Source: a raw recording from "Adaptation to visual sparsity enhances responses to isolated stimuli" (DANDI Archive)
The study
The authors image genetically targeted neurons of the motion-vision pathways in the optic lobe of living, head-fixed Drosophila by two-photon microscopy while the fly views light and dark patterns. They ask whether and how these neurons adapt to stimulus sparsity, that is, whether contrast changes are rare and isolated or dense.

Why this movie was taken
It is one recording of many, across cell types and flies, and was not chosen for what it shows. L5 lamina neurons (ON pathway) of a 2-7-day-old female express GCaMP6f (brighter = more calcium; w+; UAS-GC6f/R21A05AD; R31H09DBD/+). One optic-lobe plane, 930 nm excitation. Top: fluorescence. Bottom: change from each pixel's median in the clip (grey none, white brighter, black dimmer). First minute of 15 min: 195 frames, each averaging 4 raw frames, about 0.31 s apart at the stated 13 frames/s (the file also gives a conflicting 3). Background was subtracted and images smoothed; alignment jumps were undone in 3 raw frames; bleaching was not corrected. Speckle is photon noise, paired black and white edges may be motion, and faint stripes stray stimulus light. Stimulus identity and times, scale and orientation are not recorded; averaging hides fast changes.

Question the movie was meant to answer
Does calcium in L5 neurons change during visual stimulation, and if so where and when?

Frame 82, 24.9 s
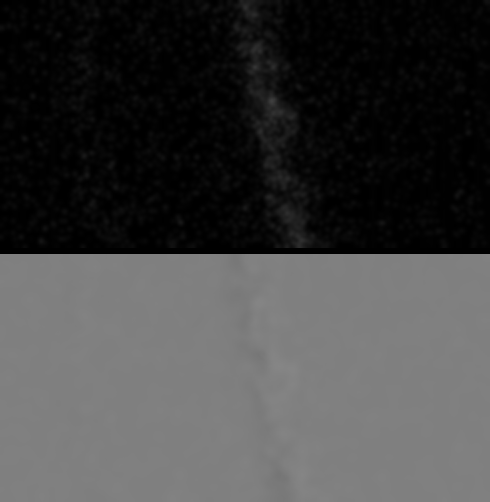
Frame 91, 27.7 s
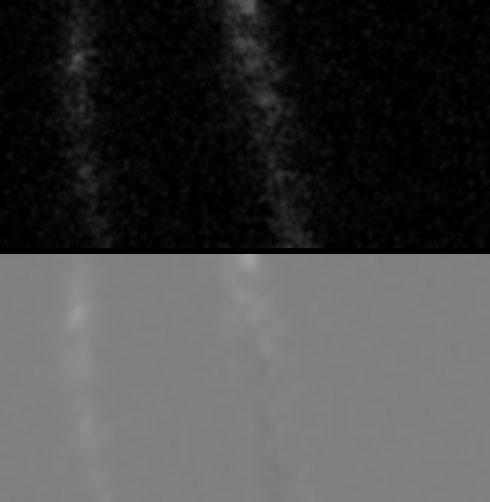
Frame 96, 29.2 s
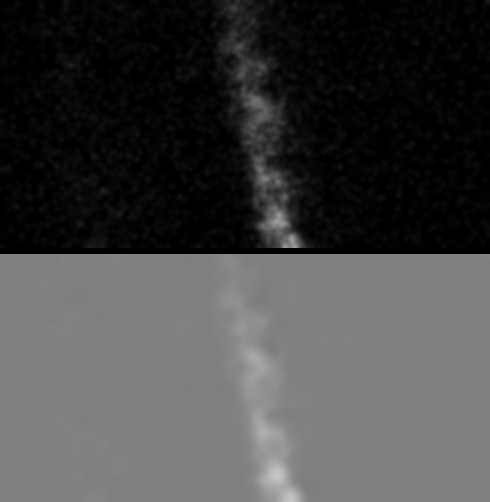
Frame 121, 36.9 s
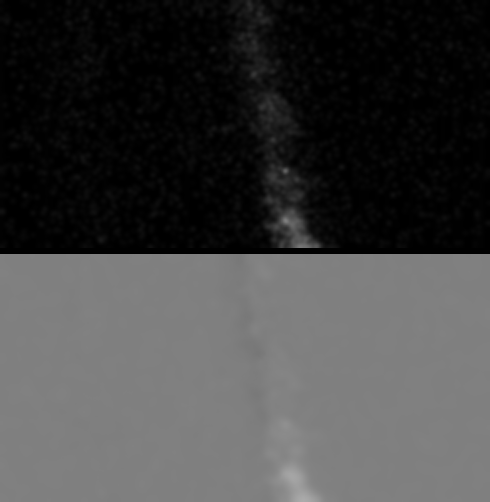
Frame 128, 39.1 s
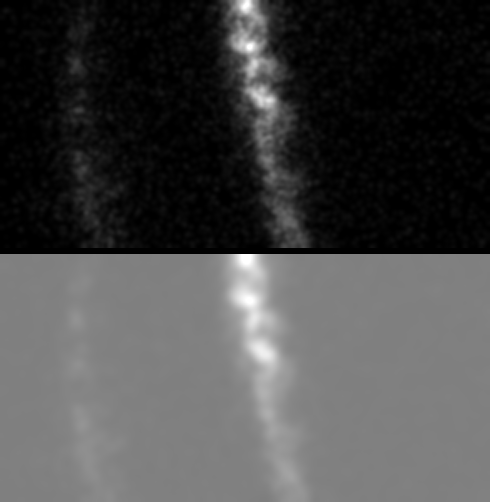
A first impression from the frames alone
Two near time-palindromes, about 33.4 s and about 51.6 s, with responses that mirror in the first and only partly in the second. Using the note times, events pair up around about 33.4 s: sweeps near 28.3 and 38.4 s run in opposite directions, one-end local rises fall near 30.2-30.5 and 36.6 s, weak band-wide rises near 25.2-26.2 and 40.6-40.9 s, and the quiet period sits between. Around about 51.6 s, opposed sweeps near 46.8 and 56.5 s pair, as do speckle maxima near 48.0 and 55.4 s and speckle loss and return near 50.8 and 52.9 s. The calcium is not symmetric there: patchy activity at 53.2-55.7 s has only a smooth decay as its counterpart (about 47.6-50.1 s), and the mid-band spots at 45.8 s have no separate partner near 57.5 s. A pattern shown and then played back would turn each light increment into a decrement, so a rectifying ON cell should answer only one member of some pairs. The surviving pairs would then be narrow bright features and the missing partners bright-to-dark edges. The stimulus interpretation is inference. If right, the clip contains matched increment/decrement comparisons within the same columns.

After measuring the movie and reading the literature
Fly neurons answer a display run both ways
In this one-minute recording, stray screen light and the calcium of a fly's brightness-sensing L5 cells form two mirror-image pairs, as if one moving pattern was swept forwards and back along two axes, and in the second pair the cells respond more while light rises than in the mirrored fall.

L5 cells carry brightening signals into the fly's ON motion pathway. The reader saw this minute run forwards and then backwards about 33.4 and 51.6 s. In this movie that is correct. The decisive test of the cause, the stimulus log, is not available, and the calcium mirror repeats less well in other flies: 2 of 3 flies for the first pair, 1 of 3 for the second.

Background speckle, a proxy for screen light, folds at 33.5 and 51.6 s with r about 0.98. Calcium in 20 bins along the band folds at 0.96 and 0.91, against 0.61 and 0.65 when space is flipped; only 0.8% and 1.2% of other centres do as well. Paired sweeps run in opposite senses, with the same midpoint in 20 of 20 bins to about 0.1 s. Minor events pair too. The band average proves nothing, folding equally about 42.8 s, and light barely separates reversal from repetition in the second pair.

Another L5 fly and a Mi1 fly share seven flashes and four epochs at the same times, so the sequence is imposed by a common stimulus. Sweeps oppose in 6 of 6 pairs over the three flies, one slope being weak. The simplest reading is one pattern drifted in two opposite-direction pairs; content and axes are inferred.

Is the imperfect symmetry due to ON rectification? All three flies ignore flash offset: 7 of 420 bin-flashes rise after OFF, 418 of 420 at ON. During slowly rising light at 53-55 s calcium exceeds the mirrored fall in 3 of 3 flies at every lag tried, with matched stray light in the main movie (0.147 v 0.154). But over four windows and three flies rising light wins in only 8 of 12 without lag (1 of 4 in the main movie), and 11 of 12 after deconvolution with an assumed decay. So rectification is likely for the second pair; a general rule is not shown. Adaptation, order and direction are untested with one presentation each.

Processing: averaging four frames and smoothing blur events but cannot create reversed order. Background subtraction weakens stray light, which is why speckle was used. The one-minute excerpt cuts the second fold at 8 s. Clipping of the brightest display values was not measured.

The source paper could not be read; its record describes sparsity adaptation. ON-only, non-directional answers to moving edges are published for C2/C3 (PMC13211874). What remains new is a small L5 example, useful mainly for inferring stimulus structure.

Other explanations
1. Coincidence of four similar, nearly evenly spaced pulses. Explains the band mean (0.97-0.99 at 42.8 s too). Against: bin-resolved folds rank in the top 0.8% and 1.2% of centres in this movie, minor pairs match. For it: pair 2 is not special in the second L5 fly. 0.03 for pair 1, 0.12 for pair 2.
2. Background is scattered GCaMP light, not display light. For it: background correlates with own tissue at 0.53-0.74. Against: 0.95 with the other L5 fly and different peak times (48.0 v 46.9 s, 55.4 v 56.6 s). 0.07.
3. Tissue motion or spontaneous waves. Against: same epoch times in three flies. <0.02.
4. Asymmetry from calcium kinetics, adaptation, order or direction. Kinetics shape the main movie's comparisons (three of four change with lag) but not E4 v E3. Adaptation, order and direction cannot be separated with one presentation each. 0.3.
5. Four separate stimuli resembling mirrored passes. Not excluded without the log. 0.08.

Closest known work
NEAREST OPENED: PMC13211874 (passages). ON-responsive C2/C3 cells answer ON but not OFF edges in eight directions with no direction preference; edges in four directions are used to identify T4/T5 terminals. Same: opposite-direction moving probe and ON-only answers. Left as new: only the L5 example folded about a reversal time, in one movie (first pair in two).
PMC8371135 (passages opened): Tm9/Tm4 responses to full-field ON/OFF flashes and bars. Same kind of ON/OFF comparison; other cells and stimuli, no palindrome.
PMC8967382 (not opened; title and abstract opening only): first-order interneurons distributing contrast and luminance to ON and OFF pathways; background only.
No paper found plots L5 calcium folded about a motion reversal; searches covered titles and abstracts only.

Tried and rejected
Band-mean fold as evidence: rejected, folds equally at 42.8 s. Stray light alone as proof of reversal in pair 2: rejected (0.951 v 0.945; against it in the other L5 fly). General rule 'rise beats fall in all windows': rejected for the main movie without lag, 1 of 4. My earlier '0.79 v 0.47, 20/20 bins' for 24.2-26.2 s depended on window and lag: 0.71 v 1.04 with none, so it is withdrawn. Calcium palindrome in Mi1: fails in both pairs. Mi1 background fold at 33.5 s is 0.52, below its surrogate maximum 0.77; at 51.65 s the other two flies' background folds (0.88, 0.72) are also below their surrogate maxima (0.98, 0.94). In calcium, rec_16123675 equals its surrogate maximum in pair 1 (0.77 v 0.77) and is below it in pair 2 (0.53 v 0.62). Best-offset shifts fit Mi1 pair 1 better than reversal (0.701 v 0.524). Circular surrogates have few independent samples. Windows beyond 8 s about 51.6 s cannot be tested because the clip ends.

